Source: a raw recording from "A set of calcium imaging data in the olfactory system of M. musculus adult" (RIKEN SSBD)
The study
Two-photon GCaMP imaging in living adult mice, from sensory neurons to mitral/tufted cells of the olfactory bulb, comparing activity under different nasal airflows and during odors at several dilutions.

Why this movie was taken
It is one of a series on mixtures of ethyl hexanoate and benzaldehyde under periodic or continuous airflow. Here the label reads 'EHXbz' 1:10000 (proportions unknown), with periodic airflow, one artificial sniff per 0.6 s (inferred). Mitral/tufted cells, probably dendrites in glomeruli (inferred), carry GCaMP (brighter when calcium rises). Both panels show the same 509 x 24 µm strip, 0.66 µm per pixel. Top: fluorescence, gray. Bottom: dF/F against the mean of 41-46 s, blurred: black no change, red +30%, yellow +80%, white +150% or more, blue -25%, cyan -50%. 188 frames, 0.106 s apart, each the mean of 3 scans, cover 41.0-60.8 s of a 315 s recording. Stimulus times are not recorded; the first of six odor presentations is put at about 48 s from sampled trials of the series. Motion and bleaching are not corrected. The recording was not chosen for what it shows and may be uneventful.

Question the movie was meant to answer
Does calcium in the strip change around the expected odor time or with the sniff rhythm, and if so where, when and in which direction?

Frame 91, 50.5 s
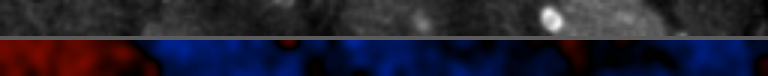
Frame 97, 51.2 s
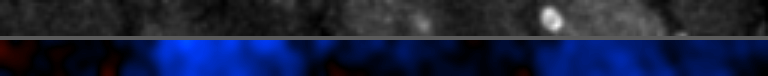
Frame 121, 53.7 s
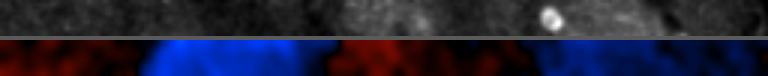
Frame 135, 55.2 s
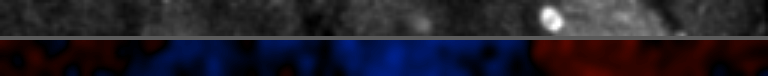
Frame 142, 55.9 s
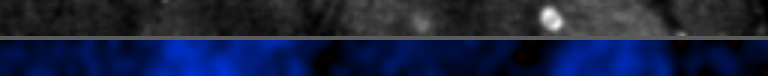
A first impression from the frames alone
A roughly 10 s depression follows excitation in one glomerulus but not in its more strongly excited neighbor. Seen: mitral/tufted dendrites in the second glomerulus double their signal, then pass below their mean by 50.5 s, reach about -22% at 51.8 s and remain depressed with partial recovery to 60.8 s. The far-end glomerulus rises to at least +150% and settles near its mean, so response size alone does not set the after-effect. Earlier comparison, not in these frames: under continuous airflow the same glomerulus was about equally excited but averaged only 4-6% low. Inference: the odor may leave a glomerulus-specific loss of airflow-driven input (receptor adaptation or presynaptic GABA-B), or long postsynaptic inhibition. Receptor adaptation and odor-evoked suppression are known; the dissociation from response size and the dependence on airflow are the points of interest.

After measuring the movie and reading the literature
After an odor, one glomerulus briefly ignores sniffs
After about 1.5 s of odor response, the signal of one glomerulus in a mouse's smell center falls and nearly stops following the rhythmic airflow, recovering only partly over the next 10 s, while a neighbor that the odor excited more shows no such fall; the cause is untested.

What the claim most needs cannot be run here: the other five presentations, clean-air blanks and receptor-terminal imaging are not available. The cause is therefore inferred, from one strip and one presentation per movie.

What is seen is clear. The second glomerulus from the far end doubles its signal during the odor, then falls to -22.7% at 51.80 s, averages -17.6% over 50.9-53 s and is still at -8.6% at 59-61 s. The far-end glomerulus, excited beyond the display ceiling, returns to within about 3% of its mean. The reader's observation is confirmed, with the duration a lower bound. The strong fall appears in 2 of 2 periodic-airflow movies and a weak one, partly within baseline range, in 2 of 2 continuous-airflow movies.

The missing part is largely the sniff rhythm. Its amplitude drops to about a quarter and recovers to 53-70% of baseline, below the baseline range in 12 of 12 windows whichever intensity scale is used. Two glomeruli at the other end keep theirs in the first window, so the airflow continued. The loss is uniform across the glomerulus, and mean and rhythm recover together. Neither motion after the odor, clipping nor the averaging of scans explains it.

My explanation is that odor-adapted sensory neurons also respond less to airflow. Peripheral adaptation is established for longer odors (PMC4585128), and airflow-driven basal activity differs between glomeruli (PMC13116878). Postsynaptic inhibition or spike adaptation would look the same. GABA-B is less favored, because a blocker barely changed mitral/tufted responses during odor (PMC8578712).

Several measurements go against a simple reading. Baseline is higher under continuous airflow, yet little of it is lost. Before the odor, mean and rhythm do not covary with the same slope. The dark gap is not an independent floor. In movie 26 the third glomerulus loses some rhythm in 5 of 6 windows and the fifth in 4 of 6, so the effect is strongest in one glomerulus rather than exclusive to it.

The dissociation from response size holds as an observation: a loss like the second glomerulus's would have shown in the far-end one as about -15%, and +9 to +14% was seen (gray scale). But the far-end glomerulus had only a third to a fifth of the sniff rhythm to lose, and lingering odor may lift it.

The nearest paper opened, PMC13066794, already reports suppression of odor-activated mouse glomeruli after offset. What I did not find in print is the loss of sniff-locked response after a short odor. The likely source, Iwata and colleagues 2017, could not be opened, so its Figure 7 or S7 may show it.

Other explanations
1. Long postsynaptic inhibition or intrinsic adaptation of mitral/tufted cells (about 30%). For: published post-odor suppression of ON glomeruli is attributed partly to local circuits (PMC13066794). Against: mean and rhythm recover in proportion within one glomerulus; not decisive.

2. Presynaptic GABA-B inhibition of receptor terminals (about 10%). For: glomerulus-specific, would scale input. Against: CGP35348 gave no significant net change in mitral/tufted response size and left suppression in place (PMC8578712), but measured during odor. Not testable here.

3. Motion, focus or bleaching (under 3% for the main effect). Against: shift under 0.1 native px after odor, neighbors stable, recovery, repeat in movie 26. Fading may add a few percent late.

4. Weaker airflow pulses after odor (under 5%). Against: g4 keeps 0.82-1.07 throughout. For: the late loss in g5 and that in g3 in movie 26 leave room for a small general decline.

5. Lingering odor or weak drive in g1 as the reason for the neighbor difference (about 45% as contributor). For: small rhythm; in 25 and 27 g1 stays up 29-33% (gray) at 51-53 s with bursts. Against: a loss like g2's would give -16.5% and -14.8% in g1 (gray, 28 and 26), which was detectable; seen +9.3% and +14.3%. Those positive values could themselves be lingering odor.

6. Indicator overshoot. Unlikely: g1 decays from a larger peak without undershoot.

7. Averaging or display. Frames average 3 scans (0.106 s, over five samples per sniff) and are the same before and after odor, so averaging cannot create the loss. Three intensity scales agree.

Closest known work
NEAREST: PMC13066794 (opened), post-odor dynamics in mouse mitral/tufted glomerular dendrites and locust antennal lobe. Same: ON-responding glomeruli are suppressed after odor offset; after 1 s odors, odor information decays to chance on average after about 10 s. Left as new: loss of sniff-locked amplitude after the odor, and the comparison of pulsed with continuous airflow; I saw neither in the passages read. It used awake mice and population vectors.

PMC4585128 (opened): 30 s odor reduces later odor responses of the same glomeruli for minutes; nerve stimulation is unaffected, pointing to receptor adaptation; slope across glomeruli near 1. Differs: wide-field, long odor, probes odor rather than airflow.

PMC8578712 (opened): artificial inhalation, GABA-B blockade with little net effect on mitral/tufted responses. Differs: measured during odor.

PMC13116878 (opened): basal glomerular activity partly driven by airflow and different between glomeruli; cites Iwata 2017. Differs: no after-effect of a short odor found in the passages read.

PMC7378796 (opened): sniff-locking of receptor terminals and mitral/tufted cells. Differs: no post-odor loss found in the passages read.

PMC7073388 (opened): homologous glomeruli differ in respiration-locked rhythm before and after odor. Differs: no depression after odor found in the passages read.

PMC6597857 (not opened; abstract only): artificial inhalation and odor dynamics by cell type.

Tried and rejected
Drift, focus, bleaching as the main cause: rejected; motion during the odor itself is untested because registration fails there. Dark-end clipping: rejected. Dependence on the gamma correction, the intensity scale or a fixed fit frequency: rejected, g2 is below baseline in 12 of 12 windows on all three scales. Loss of airflow pulses: rejected for the first 2 s (g4, g5 unchanged); a small later decline is not excluded. Patchy effect of a few dendrites: rejected. Strict exclusivity to g2: rejected by g3 (5 of 6 windows) and g5 (4 of 6) in movie 26. The dark gap as an independent floor: rejected, it carries g2 signal (r = 0.66 and 0.67). One gain line covering both pre- and post-odor fluctuation: not supported before odor (slopes 1.06 and 0.23). Response size as sole cause: not supported, but unequal airflow drive and g1 after-bursts confound the comparison. Separating receptor adaptation, GABA-B and postsynaptic inhibition: not possible here. Searches for the source paper and the odor-afterimage paper did not return them.

